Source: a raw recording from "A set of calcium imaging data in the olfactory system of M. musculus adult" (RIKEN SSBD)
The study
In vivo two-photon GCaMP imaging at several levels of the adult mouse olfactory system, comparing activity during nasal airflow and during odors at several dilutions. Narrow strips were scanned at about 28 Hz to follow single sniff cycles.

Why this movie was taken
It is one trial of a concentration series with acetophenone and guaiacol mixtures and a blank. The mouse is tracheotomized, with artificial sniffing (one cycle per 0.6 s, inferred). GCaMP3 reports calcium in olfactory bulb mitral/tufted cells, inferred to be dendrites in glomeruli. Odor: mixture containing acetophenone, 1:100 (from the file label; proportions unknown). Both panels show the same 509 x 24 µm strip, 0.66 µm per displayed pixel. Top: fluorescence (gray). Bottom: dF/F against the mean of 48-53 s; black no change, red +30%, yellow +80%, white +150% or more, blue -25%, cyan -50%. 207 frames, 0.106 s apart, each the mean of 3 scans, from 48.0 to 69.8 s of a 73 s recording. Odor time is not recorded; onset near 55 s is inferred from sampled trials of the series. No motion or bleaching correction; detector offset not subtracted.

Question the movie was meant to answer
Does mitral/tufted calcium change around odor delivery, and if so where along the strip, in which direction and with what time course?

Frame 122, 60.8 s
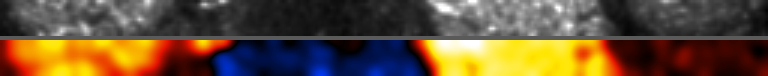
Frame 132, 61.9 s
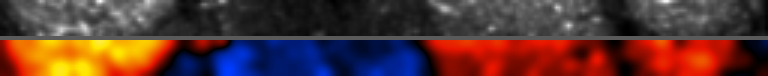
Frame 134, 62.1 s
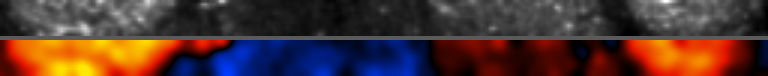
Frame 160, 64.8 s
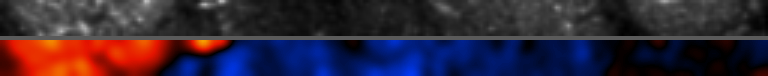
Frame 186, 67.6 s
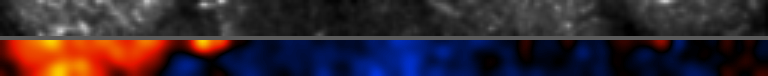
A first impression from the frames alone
A tiny patch dips at odor offset, then rebounds to a long, nearly unmodulated plateau. Seen: the patch stays active after the units beside it fall silent, drops to about +10% near 61.9 s, returns to orange-yellow levels by 62.9 s, and holds near +50% (core about +70%) to the end with little 0.6 s rhythm. Compact bright spots stand in the same place in the fluorescence panel. Every other active region either pulses with the sniff or returns to rest. Inference: this may be one or a few cells, perhaps external tufted or other juxtaglomerular labelled cells, with persistent firing; a dip and rebound at offset would fit brief inhibition followed by intrinsic activity. Cell identity is unknown.

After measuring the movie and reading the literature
A small spot stays active after the smell
In a mouse's olfactory bulb, a spot a few micrometres wide dims for under a second as a strong odor ends, then brightens again and stays bright for at least seven seconds, while the glomerulus next to it stays dim for about the first five.

What could not be tested comes first: no measure of odor at the nose, no sensory-neuron channel, no cell marker, no spikes, and one trial per odor and dilution in one mouse. The cause is therefore open. The time course is not.

Two compact spots lie at the border of the second glomerulus (G2), cut by the top edge of the strip. Spot A follows each sniff during odor, dims as the odor ends, and recovers to a level held to the end of the excerpt. After local background subtraction it goes from 4.00 to 2.58 to 4.47 times baseline, and is 3.69 at the end; the dip depth of 1.42 compares with at most 0.03 at other times. Spot B follows. G2 stays below baseline until about 66 s.

The count is 3 of 4 odor trials for dip and rebound, 0 of 1 blank. Acp900 goes against it: a step down with no recovery. Gua900 is weaker evidence because G2 returns beside it. A flat high plateau occurs in this trial only.

Could processing create it? Each frame averages three scans, which smooths over 0.1 s but cannot make a dip and a 7 s plateau. The 4 um blur mixes neighbours, but the less smoothed gray panel shows the same; its values were linearised with the stated gamma. Undeducted detector offset lowers percentages only. The excerpt ends at 69.8 s, so the plateau's end is unknown. A single plane cannot exclude a local depth shift, though drift is below half a pixel.

Against the first reading: the minimum is +0.17; the plateau keeps the sniff rhythm at about baseline size; the left glomerulus also stays raised; the fall is no faster than that of G3, and a sniff-linked bump lies inside the dip. Inhibition is therefore not needed, and nothing points to an external tufted cell.

Against persistent discharge: the spot's rhythm is delayed after odor by 168 ms here and 162 ms in Gua300, against 31 ms in the blank, as if weak odor still drove it. Against lingering odor: the delay is only 49 and 42 ms in the 1:900 trials, and a clearing odor should not produce a rise followed by a flat level. I put them at about 45% lingering odor and 40% persistent discharge.

The nearest opened paper (PMC7485133) reports mitral firing that outlasts strong odor. Offset events at glomerular borders are also known (PMC3578271). What is left as new is the gap before the sustained part, in a spot beside a silent glomerulus. The source paper and the afterimage paper could not be read.

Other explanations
1. Persistent discharge of a mitral/tufted process after strong odor (about 40%). For: known kind, highest after the 1:100 trial, weak sniff modulation relative to level, neighbour silent. Against: the rhythm persists with a phase delay; 1:100 is a single trial; spiking not measured.
2. Brief inhibition followed by intrinsic activity of an external tufted or other juxtaglomerular cell, the first reader's reading (about 7%). For: timing. Against: the fall is no faster than G3's, never goes below baseline, and carries a sniff bump; no cell marker.
3. Movement or focus change (about 5%). Against: checks, repeat in 2 of 3 other odor trials, absence in the blank. Not excluded: a local depth shift; the spot is at the strip edge and sits about 4 px higher in Gua300 and Acp900.
4. Light from G2 (about 3% here). Against: G2 below baseline. It does explain the Acp900 colour-panel rebound and may inflate Gua900.

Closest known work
Nearest opened: PMC7485133 (review, passages): mitral cells respond to strong sensory stimulation with sustained firing that continues after odor (citing Adachi 2005, Matsumoto 2009); tufted spiking is phase-locked without it. Same: persistence after strong odor. Left as new: the offset gap before the sustained part, and its confinement to a small spot beside a glomerulus below baseline.
PMC3578271 (opened, passages): juxtaglomerular OFF responses, and rebound firing in odor-inhibited cells; about 80% of responding cells within 20 um of the glomerular border. Differs: OFF rises were transient, rebound cells were inhibited by odor; this spot is excited by it.
PMC6597857 (opened, passages): mitral excitation outlasting sensory input, often beyond 4 s. Differs: single inhalations, no gap.
PMC8059884 (opened, passages): some glutamate signals onto mitral/tufted dendrites return slowly after offset. Differs: no rebound in the passages read.
PMC6397952 (opened, passages): some mitral/tufted cells respond to concentration decrements. Differs: single-sniff scale.
PMC5890244 (opened, passages): sister cells have diverse time courses. Differs: first sniff only.
PMC3761593 (Patterson 2013, odor afterimage): not openly readable, only its title seen.
Search results not listed here were seen as openings only.

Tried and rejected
Tests the claim needs. Run: local background subtraction (35, 37), dip against other times (37), drift (18), saturation (22), rhythm and phase (18, 22, 37), decay against G3 (37), blank and three odor trials (35, 37). Cannot be run: odor concentration at the nose, sensory-neuron signal, cell identity, spiking, depth series, repeats of one odor and dilution.
Rejected: spill-over for this trial; lateral drift; saturation in this trial; absence of rhythm; uniqueness of persistence; Acp900 as a repeat. Withdrawn from my first version: 'dip in 3 of 3 other odor trials', true only of the colour panel; Acp900 has no locally subtracted dip. Saturation does touch the spot during odor in Gua300 (0.38 of its pixels at most) and Acp900 (0.67), so their pre-dip levels are underestimates; none after 62 s.

